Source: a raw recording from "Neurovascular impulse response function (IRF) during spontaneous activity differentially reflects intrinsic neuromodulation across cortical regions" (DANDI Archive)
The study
The authors use widefield imaging of dorsal cortex in awake, head-fixed mice to ask whether the coupling between spontaneous neuronal activity and blood signals depends on neuromodulators such as norepinephrine, while pupil, whisking and body movement track arousal.

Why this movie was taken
It is one of many resting-state recordings, not chosen for what it shows, and may be uneventful. Male Thy1-jRGECO1a mouse with a GRAB-NE sensor, windows over both hemispheres, anterior up (picture may be rotated or mirrored). Three panels show the same field: left, population neuronal calcium (jRGECO1a); middle, norepinephrine (GRAB-NE); right, total haemoglobin (blood volume, from reflectance). Grey is each pixel's clip median; brighter is more, darker less; black is outside the exposed cortex. No stimulus. The clip covers 0 to 54 s in 181 frames, 0.3 s apart; middle and right panels were sampled every 0.6 s, with alternate frames interpolated. Fluorescence was corrected for haemoglobin absorption, but vessel artefacts can remain; smoothed, no added motion or bleaching correction. Single cells are not resolved; scale not recorded. Pupil, whisking and movement are given as 2 s means.

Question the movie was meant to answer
How do calcium, norepinephrine and blood volume vary over space and time at rest, and how do they relate to each other and to arousal?

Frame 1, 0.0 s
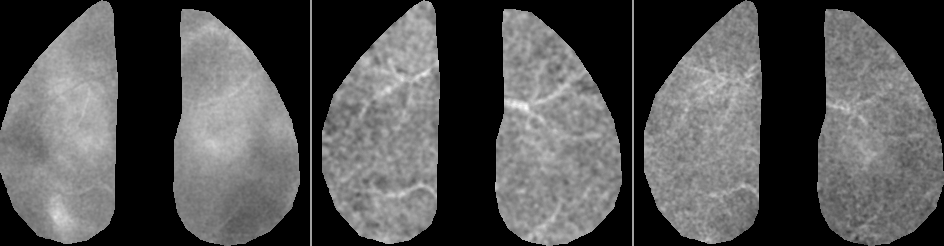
The dorsal cortex of an awake mouse is working without a stimulus, and three of its partners are followed together. Thy1-expressing excitatory neurons carry jRGECO1a, whose signal reports pooled calcium from their spiking and from their processes. Locus coeruleus axons spread through the cortex and release norepinephrine, read by GRAB-NE. Pial arteries and the vessels they feed set total haemoglobin. In other work, active neurons and astrocytes dilate arterioles, so blood volume rises about a second or more after calcium, whereas norepinephrine rises with arousal and can constrict vessels. The recording probes how these influences combine at rest.

At this moment excitatory activity is raised over much of both hemispheres: calcium averages about 1.5% above its median, highest in a small posterior focus in one hemisphere and a broad central region of the other, and lowest in lateral cortex. Norepinephrine is close to its median in the tissue (about 0.4% above), suggesting no large release at this instant. Blood volume is also raised on both sides, by 0.7 to 1.1 µM, with branching surface vessels and the central cortex under the broad calcium patch standing out. The same vessels show in the norepinephrine panel, probably from incomplete haemoglobin correction rather than transmitter. One frame cannot show whether blood is following calcium.

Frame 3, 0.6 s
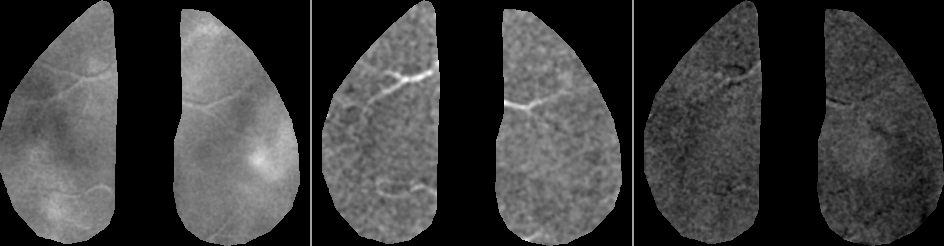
Excitatory populations are taking turns rather than holding a steady pattern. jRGECO1a calcium in the broad central patch subsides within about 0.3 s, while lateral cortex rises in both hemispheres. That rise fades in the hemisphere with the posterior focus, but in the other it strengthens into a compact lateral focus by 0.6 s. Such brief, roughly mirrored but unequal activation is typical of resting cortex, where callosal and thalamic connections probably recruit linked areas.

Total haemoglobin falls across both hemispheres, including beneath the active lateral cortex, so blood volume is not tracking local calcium here. The new lateral activity is too recent for a conventional dilation to have followed. Widespread constriction is possible, but so fast and uniform a drop, with paired dark and bright vessel edges, could also reflect brain movement or pulse. Tissue GRAB-NE shows no clear surge to explain it; its sharper vessels probably share the artefact.

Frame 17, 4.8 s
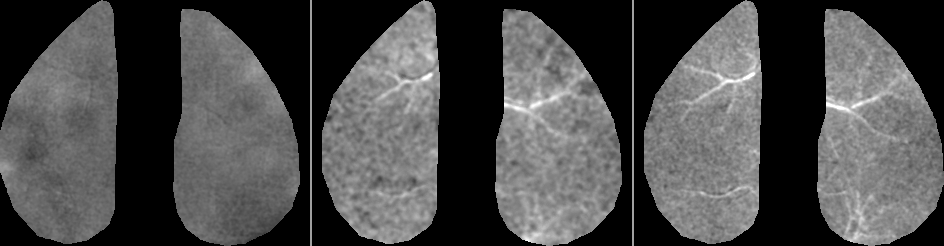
Excitatory neurons across the dorsal cortex appear to fall silent for an instant, and cortical blood volume then refills. At 1.8 s jRGECO1a drops by about 4% in both hemispheres, deepest in frontal and central cortex and shallower posteriorly, and is back near its median 0.3 s later. A synchronous down state could do this, because the indicator halves in about 0.4 s in vivo (PMC4846379) and the drop is regional. Norepinephrine and blood volume do not share it, however, and one frame cannot exclude a movement or illumination fault. At 2.1 s calcium rebounds in anterior cortex of one hemisphere, then passes through smaller lateral foci before settling low and nearly even.

Total haemoglobin falls until about 1.2 s, to 1.5 µM below its median, then climbs with one small dip to about 1 µM above by 4.8 s. Posterior surface vessels brighten first in one hemisphere, and the large anterior branches stand out later on both sides. This gradual course makes a slow vascular swing more likely than the pulse I suggested earlier, although the mouse has begun to move and vessel edges may shift. The refill is bilateral while the 2.1 s activity is one-sided, so a shared vascular or arousal influence is probably involved.

GRAB-NE brightens across tissue at 4.2 s but is back by 4.8 s, too brief and uniform to claim norepinephrine release. Its vessels turn dark and then bright, probably residual haemoglobin absorption.

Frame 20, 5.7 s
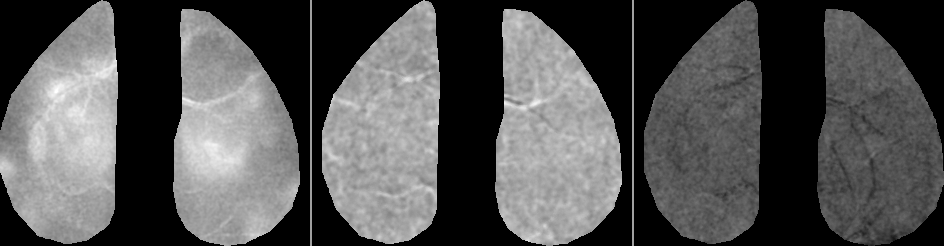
Excitatory neurons switch from scattered activity to a strong bilateral burst. At 5.1 and 5.4 s jRGECO1a shows only small changing foci, including one posterior in one hemisphere and one anterior in the other. By 5.7 s calcium rises across central cortex on both sides, with distinct anterior and lateral hot spots in one hemisphere, while much of frontal and far lateral cortex lags. That regional, roughly mirrored pattern suggests linked sensorimotor areas recruited together, possibly with a movement.

Total haemoglobin falls across both hemispheres by 5.4 s, before the burst, so the burst did not cause it. Surface vessels go from bright to dark. Constriction may contribute, but so abrupt a drop could also include movement or pulse, so the earlier refill is less securely a purely slow vascular swing.

Tissue GRAB-NE rises by 5.4 s and is slightly lower at 5.7 s. Arousal-linked norepinephrine release is plausible, but the opposite haemoglobin change and vessel contamination leave incomplete absorption correction as a strong alternative.

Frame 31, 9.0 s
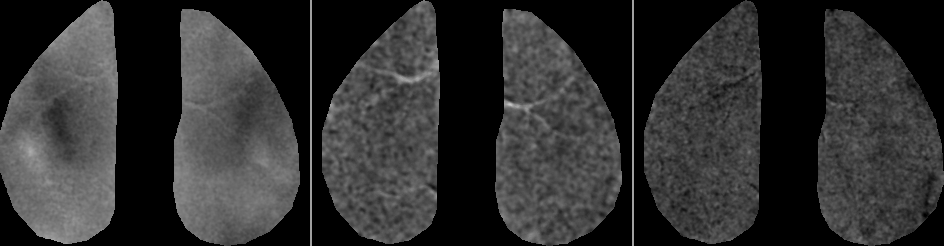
Excitatory populations finish their bilateral burst and return to small, shifting assemblies. Calcium peaks at 6.0 s, about 3% above its median, with intense paired foci in central cortex, weakens by 6.3 s and is largely gone by 6.9 s. Lateral cortex of one hemisphere then peaks near 7.2 s, and lateral foci appear on both sides at 8.4 s, stronger in the other hemisphere. By 9.0 s an elongated trough lies beside that stronger focus, with a fainter counterpart across the midline. Less excitatory drive or local inhibition could produce it. The pupil is widest so far during 6 to 8 s, so the burst probably belongs to a small arousal rise.

Total haemoglobin recovers unevenly, first in central and posterior cortex by 6.6–6.9 s, then more widely by 7.8–8.4 s. This delay and location fit a weak, brief dilation after the burst, but volume falls everywhere by 9.0 s, so a shared vascular influence or movement also matters.

Tissue GRAB-NE stays about 1% above its median through 7.2 s, dips, rebounds at 8.4 s, then plunges by about 2% within 0.6 s. Its persistence makes release around the burst plausible. The plunge is too abrupt and uniform to be read as transmitter clearance, and it comes with a haemoglobin fall, so it is probably optical.

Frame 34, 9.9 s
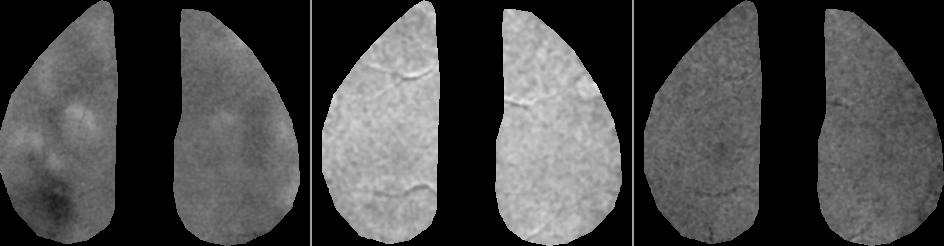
Norepinephrine tone probably holds steady across dorsal cortex while excitatory neurons keep reorganising locally. Tissue GRAB-NE is about 1% above its median at 8.4 s, 1% below at 9.0 s and 1% above again at 9.6 s, in both hemispheres alike, and stays there at 9.9 s. A sensor that takes time to release its ligand should not drop and recover within one sampling interval, so the return to the earlier plateau is better read as the end of a one-sample optical dip than as new locus coeruleus release. Abrupt swings of this kind also occur in a control mouse whose mutant sensor is designed not to respond to norepinephrine. Total haemoglobin is still low at 9.6 s and recovers only slightly by 9.9 s, and paired bright and dark vessel edges suggest brain movement.

jRGECO1a shows the earlier central trough filling by 9.3–9.6 s. By 9.9 s central and lateral foci appear in that hemisphere beside a deep posterior trough, with only a faint central counterpart opposite. Calcium therefore stays regional and lopsided under a nearly uniform norepinephrine signal. Any dilation from these foci has not had time to develop.

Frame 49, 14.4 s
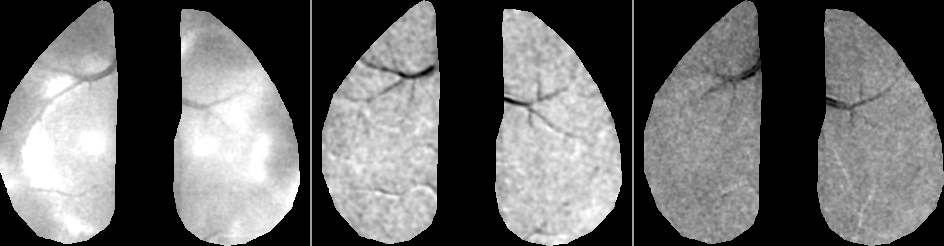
Excitatory populations enter the strongest bilateral activation so far. jRGECO1a shows only regional events first: a lateral focus at 10.8 s with a weaker counterpart opposite, paired central foci at 11.4–11.7 s, then relative quiet. A first bilateral rise of about 2% comes at 13.5 s and subsides by 13.8 s. Calcium then surges to more than 4% by 14.4 s across central, lateral and posterior cortex on both sides, with intense lateral zones and roughly mirrored central foci, while frontal cortex lags. Whisking is at its highest so far in the two seconds before, with the pupil still small, so whisking or movement probably recruits these linked sensorimotor areas.

Tissue GRAB-NE falls from its plateau to just below median between 12.6 and 13.8 s, compatible with fading release, then jumps by about 1.6% on both sides at 14.4 s. Renewed locus coeruleus recruitment is plausible. The 13.5 s calcium rise precedes the jump, but the order within the main burst is unresolved.

Total haemoglobin swings repeatedly before the burst, and the large anterior vessels lose signal sharply at 11.4 s and recover within 0.6 s. At 14.4 s tissue volume rises by about 1.5 µM, but evenly and without a branching arterial network standing out, so burst-driven dilation cannot yet be credited. The anterior vessels are dark again, in all three panels, so movement or imperfect correction may contribute.

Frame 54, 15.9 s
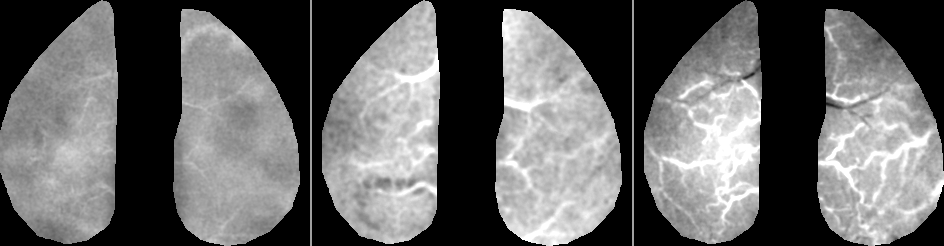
The cortex now shows its clearest sign of neurovascular coupling so far: vessels fill as the excitatory burst burns out. jRGECO1a activity moves from lateral toward central cortex by 14.7 s, dips slightly, peaks again centrally at 15.3 s with posterior spread in the opposite hemisphere, and by 15.9 s has fallen to under half its peak, though still about 2% above its median. The pupil widens from 27 to 34% of eye diameter around the burst, so this is an arousal event. Total haemoglobin climbs steeply, and a branching, tortuous surface network, probably dilating pial arteries, stands out by 15.0 s and brightens further as calcium falls.

This filling is strongest in central and posterior cortex, where calcium surged and volume rises by 2 to 3 µM. Frontal cortex, weakly active, fills by only about 1.2 µM at 15.0 s and has lost more than half of that by 15.6 s. That regional match favours activity-driven dilation over a purely global pressure or movement effect. The large anterior vessels stay partly dark, so they may be veins or displaced by movement.

Tissue GRAB-NE remains raised but declines unevenly, most in lateral cortex of one hemisphere. The early frontal drain could involve norepinephrine, but weak frontal drive explains it as well, and GRAB-NE vessels turning bright alongside haemoglobin show that blood contamination persists.

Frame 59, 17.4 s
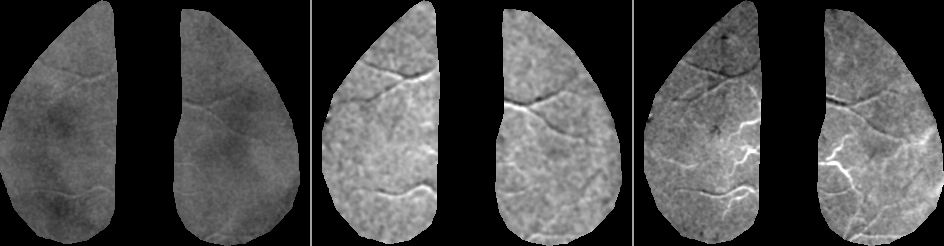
The dilated vessels are returning toward resting volume as the drive that probably opened them disappears. Total haemoglobin stays high through 16.2 s, then drains steadily. Fine branches and lateral segments of the pial network fade first, while trunks near the midline in central and posterior cortex are still filled at 17.4 s. This progressive retreat, starting about a second after the last central calcium peak, fits arterial recoil after activity-driven dilation. The mouse is nearly still and barely whisking during these seconds, so sustained movement is unlikely to drive the drain. Frontal cortex returns to about its median, slightly below in one hemisphere, which needs no active constriction there.

Excitatory populations lose their remaining 2% of raised calcium and cross below their median in both hemispheres by 17.1 s, after a brief posterior focus at 16.2 s and a fading oblique band in the same hemisphere at 16.8–17.1 s. Lost drive or post-burst inhibition could explain this quiet. Arousal itself has not yet faded, since the pupil stays at 34%.

Tissue GRAB-NE evens out and stays about 1.6% above its median until 16.8 s, outlasting the burst, then falls to 0.6% by 17.4 s. Fading norepinephrine release is plausible, with sensor kinetics adding to the lag, but haemoglobin falls too, so residual absorption may contribute.

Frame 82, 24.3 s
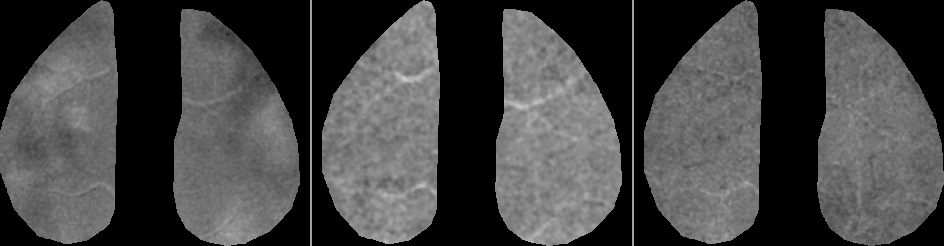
The activity-driven dilation runs its course, but blood volume and the norepinephrine signal both rise once more before the cortex calms. The midline trunks stay filled while tissue haemoglobin falls below median at 18.6 s. Volume then rebounds to 1.5–2 µM above median at 19.8 s in both hemispheres, frontal cortex included, the trunks brighten again, and by 21.0 s they have faded. The dilation therefore outlasted the calcium burst by several seconds. The rebound follows only modest, shifting calcium foci and comes after movement resumes, so a shared vascular or movement-related influence probably drives it. The large anterior vessels brighten only at 21.0 s, perhaps as draining veins, but they brighten in GRAB-NE too, so contamination or movement is likely.

Tissue GRAB-NE is near its median by 18.6 s, dips, then rises to 1.4% at 20.4 s, nearly its level during the burst, and fades by 22.2 s. A locus coeruleus event with little cortical calcium is possible. The volume rebound precedes it and the pupil stays flat, so an optical share is equally possible. A smaller rise follows near 24.0 s.

Excitatory populations keep forming modest assemblies: a one-sided posterior focus at 21.9 s, roughly mirrored central and lateral foci at 23.1 s, and lateral patches by 24.3 s. Volume rises by about 1 µM at 23.4–24.0 s, but everywhere at once, so it shows no local match to these foci.

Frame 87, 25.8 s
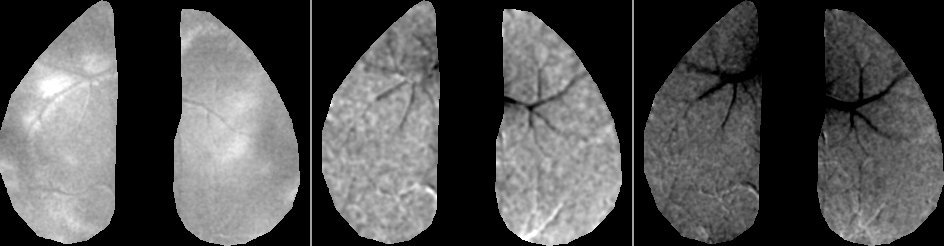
Excitatory populations enter another bilateral burst, probably an arousal episode like that at 14.4 s, since the pupil is widening again. After small shifting foci, jRGECO1a rises across central cortex on both sides by 25.2 s, then along a lateral strip in one hemisphere. By 25.8 s it peaks near 3%, in an anterolateral focus there, while the opposite hemisphere keeps a broader central focus.

Tissue GRAB-NE dips at 24.6 s and climbs in both hemispheres by 25.8 s, consistent with locus coeruleus recruitment around the burst. Tissue haemoglobin falls until 25.2 s and then splits: central and posterior cortex regain their median by 25.8 s while frontal cortex drops further. The regain could be the first dilation under active cortex, but it is only half a second old.

The large anterior vessels lose haemoglobin signal sharply between 25.2 and 25.8 s, while posterior vessels in one hemisphere turn from dark to bright. Such opposite changes argue against uniform constriction. The anterior trunks converge on the midline like veins, and in other mice the large draining veins lose haemoglobin at the start of locomotion, before the cortex fills (PMC11931294). A similar venous emptying is therefore likely, with movement-related displacement or norepinephrine-driven constriction as alternatives.

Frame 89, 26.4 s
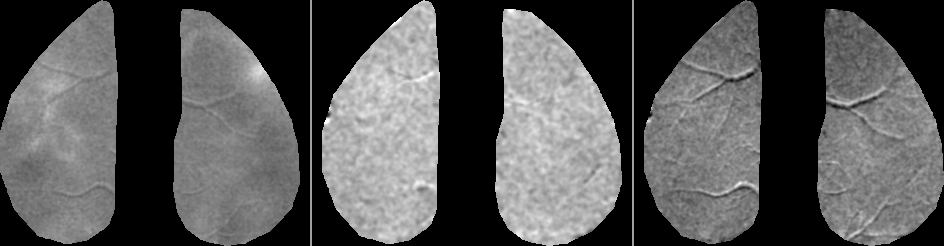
The excitatory burst collapses, leaving only local assemblies. jRGECO1a falls across both hemispheres by 26.1 s, with a small central focus surviving on one side. By 26.4 s a compact anterolateral focus has appeared in the hemisphere where activity had been central, while a weaker remnant of the earlier anterolateral focus persists opposite. Linked anterolateral areas were therefore probably recruited unequally and at different times.

Tissue GRAB-NE keeps rising as calcium falls and becomes nearly uniform, including frontal cortex. Diffuse locus coeruleus release outlasting the burst is plausible, and tissue haemoglobin now rises slightly too, which weakens simple inverse contamination as an explanation.

The large anterior vessels regain haemoglobin signal within 0.6 s and, like posterior ones, show paired bright and dark edges. This reversal is too fast for arterial constriction and relaxation, so I now favour brief venous compression or brain movement over norepinephrine-driven constriction. The small tissue rise could be early dilation, but movement makes it insecure.

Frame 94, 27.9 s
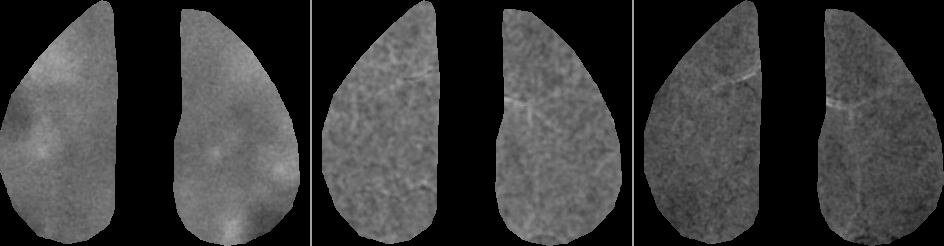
Excitatory populations return to brief, linked assemblies while the animal's arousal has not yet subsided: the pupil still averages 34% over 26 to 28 s. A lateral jRGECO1a focus at 26.7 s gives way to a broad, roughly mirrored central rise at 27.3 s, which is mostly gone by 27.6 s. By 27.9 s separate foci flank a lateral trough in one hemisphere and a posterolateral trough in the other, perhaps where drive is withdrawn or local inhibition dominates.

Tissue GRAB-NE drops steeply by 27.0 s, then drifts lower. Norepinephrine clearance could explain the slow tail, but the steep phase is fast for this sensor, runs against the wide pupil and accompanies a haemoglobin fall and changing vessel edges. Part of the 26.4 s peak was therefore probably optical, and I credited release too readily.

Total haemoglobin stays low in tissue when burst-driven dilation would be expected, unlike after 14.4 s. Constriction may be masking it, or this shorter, weaker burst recruited little dilation. The branching arterial network that filled then does not stand out now. A faint longitudinal branch brightens in one hemisphere, but it joins the large anterior vessels, so it is more likely a venous tributary than a filling artery.

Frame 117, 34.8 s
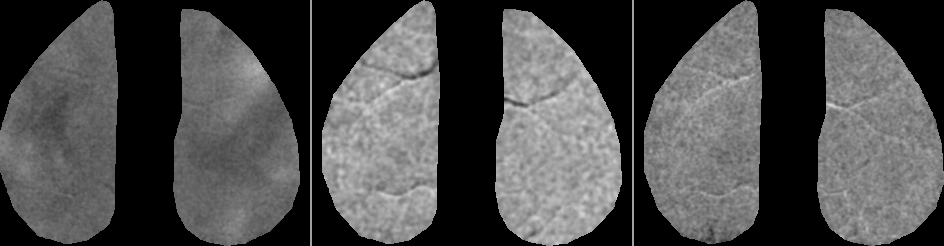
Excitatory populations split into opposing regional states, then return to weak assemblies. By 29.1 s jRGECO1a is high in lateral cortex of both hemispheres, spreading posteriorly on one side, while roughly mirrored central to anterolateral troughs flank it; 0.3 s later the troughs fill in a broad rise, strongest on one side. Withdrawn drive or local inhibition could produce these troughs. The pattern flattens by 30.3 s. A brief bilateral rise with several foci peaks at 32.1 s, is fading by 32.4 s, and leaves mainly an anterolateral focus in one hemisphere at 34.8 s.

The pial network that filled after the 14.4 s burst darkens against its surroundings from 28.2 to 29.4 s, supporting the arterial constriction I suspected at 27.9 s. Volume then rebounds to about 1 µM above median at 30.6 s, including above the previously active lateral cortex, and is back at median by 31.5 s. That delay of just over a second fits dilation, with release of constriction as an alternative. Volume is low again by 33.6 s, despite the 32.1 s activity, and rises by 34.8 s without a comparable preceding burst.

Tissue GRAB-NE broadly swings with haemoglobin, rather than against it. Shared arousal or slow vasomotion may drive both, but the pupil is steady after 30 s, and imperfect correction or movement could also couple them, so repeated norepinephrine release remains unproven.

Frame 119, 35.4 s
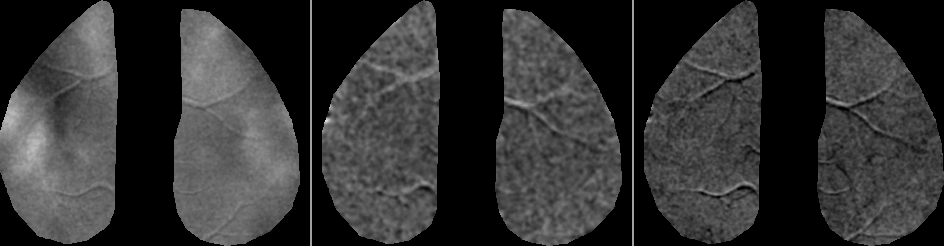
Excitatory populations reorganise from a weak anterolateral assembly into a strong, lopsided lateral one. At 35.1 s the anterolateral jRGECO1a focus persists, while troughs open in frontal and lateral cortex on both sides. By 35.4 s it is gone, and intense lateral activity ignites in the opposite hemisphere beside a deep anterolateral trough, with a weaker lateral counterpart across the midline. Medial frontal cortex also rises on both sides. The pattern resembles 29.1 s, so linked lateral sensory areas are probably recruited while neighbouring areas lose drive or are inhibited, perhaps around a movement.

Tissue GRAB-NE and total haemoglobin both fall steeply across both hemispheres within 0.6 s. Norepinephrine clearance and sensor unbinding should be slower, and constriction rarely so abrupt. Large vessels develop paired bright and dark edges and appear in all three signals, so brain movement or an optical change probably dominates. This strengthens the non-neuromodulatory explanation for their shared swings since 29 s. Dilation from the new lateral activity would not be expected yet.

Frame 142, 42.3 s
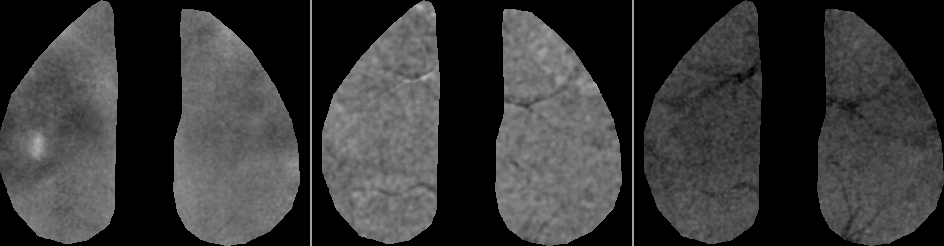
Excitatory populations fire a bilateral burst that blood volume does not follow. jRGECO1a shows anterolateral and opposite lateral foci at 37.8 s, then rises across both hemispheres at 38.4 s, with several paired central and lateral foci, and is largely over by 38.7 s. A weak central rise follows at 39.9 s and paired lateral foci at 41.1–41.4 s. By 42.3 s one compact lateral assembly remains, flanked by troughs, perhaps from local inhibition.

Total haemoglobin rebounds by 36.6 s, but more strongly opposite the intense lateral focus of 35.4 s, so it does not look like local dilation. It plunges bilaterally to about 1.4 µM below median at 37.8 s, before the burst, then swings up and down about every 1.5 to 2 s. After the burst it is low again at 39.6 s, so any dilation is hidden by a shared vascular or mechanical influence; the mouse moves strongly from 38 to 42 s. In one hemisphere a thin, straight longitudinal branch and its posterior tributaries are dark at 39.9 s and remain traceable at 42.3 s. They were also dark while the pial arteries were full at 15.6 s, so they are probably veins, and do not show arterial constriction.

Tissue GRAB-NE is slightly below median at 36.6 s, lower at 37.8 s, modestly raised near 40.2 s, then lower again. The two signals keep no fixed order and vessel contrast flips, so norepinephrine release is unproven.

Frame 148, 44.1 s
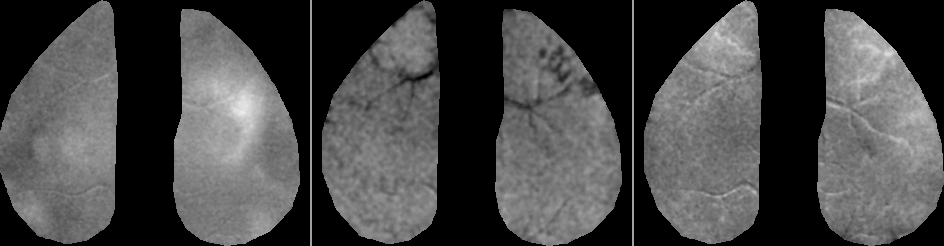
Cortical blood volume recovers, most of all in frontal cortex, while one lateral assembly fires, falls silent and fires again. Total haemoglobin climbs in both hemispheres from 42.9 s; frontal cortex reaches about 1.3 µM above its median by 43.8 s, well ahead of central cortex, and a fine branching network fills there by 43.5 s. The frontal refill leads the main calcium burst, so that burst did not drive it. Earlier modest frontal activity at 42.6–43.2 s may contribute, as may the end of a bout of movement, which quietens from 42 s while the pupil narrows. Paired edges on large vessels suggest some residual movement too.

The lateral focus of 42.3 s becomes a deep jRGECO1a trough by 42.6 s, perhaps through inhibition or lost drive. Its anterolateral neighbour flares at 43.5 s, then the original site reignites at 43.8 s with a bilateral central rise. By 44.1 s activity is strongest anterolaterally in the opposite hemisphere.

Tissue GRAB-NE changes little, drifting slightly down by the end. Waning norepinephrine could permit dilation, but its vessels and frontal patches darken where haemoglobin brightens, so residual absorption is a strong alternative.

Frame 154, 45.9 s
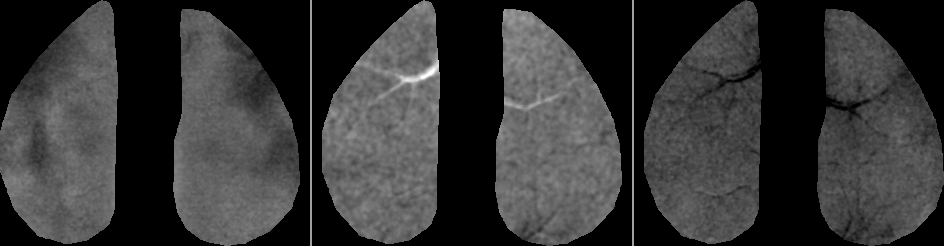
Blood drains from both hemispheres just when dilation after the calcium burst would be expected, so vascular tone or a wider mechanical influence outweighs local coupling here. Total haemoglobin peaks near 44.4 s, then falls steadily, including beneath the anterolateral cortex that had just fired; after the 14.4 s burst, vessels had filled by this delay. By 45.9 s a posterior branching network is dark in one hemisphere and the large anterior vessels have darkened too. The posterior branches behaved as veins earlier, staying dark when the arteries filled, so venous emptying or displacement is likelier than arterial constriction.

Tissue GRAB-NE falls to about 1% below its median at 45.0 s and partly recovers by 45.6–45.9 s. With the pupil small and the mouse quiet, there is little sign of arousal-linked release. Its dark frontal patches disappear as frontal haemoglobin falls and its vessels turn bright as haemoglobin darkens, strengthening residual absorption as the explanation.

Excitatory populations lose the burst within 0.3 s, and by 45.3 s jRGECO1a shows a trough at its former anterolateral core, perhaps from inhibition or lost drive. Roughly mirrored lateral assemblies flare briefly behind anterolateral troughs at 45.6 s, then collapse, suggesting linked areas still recruit each other.

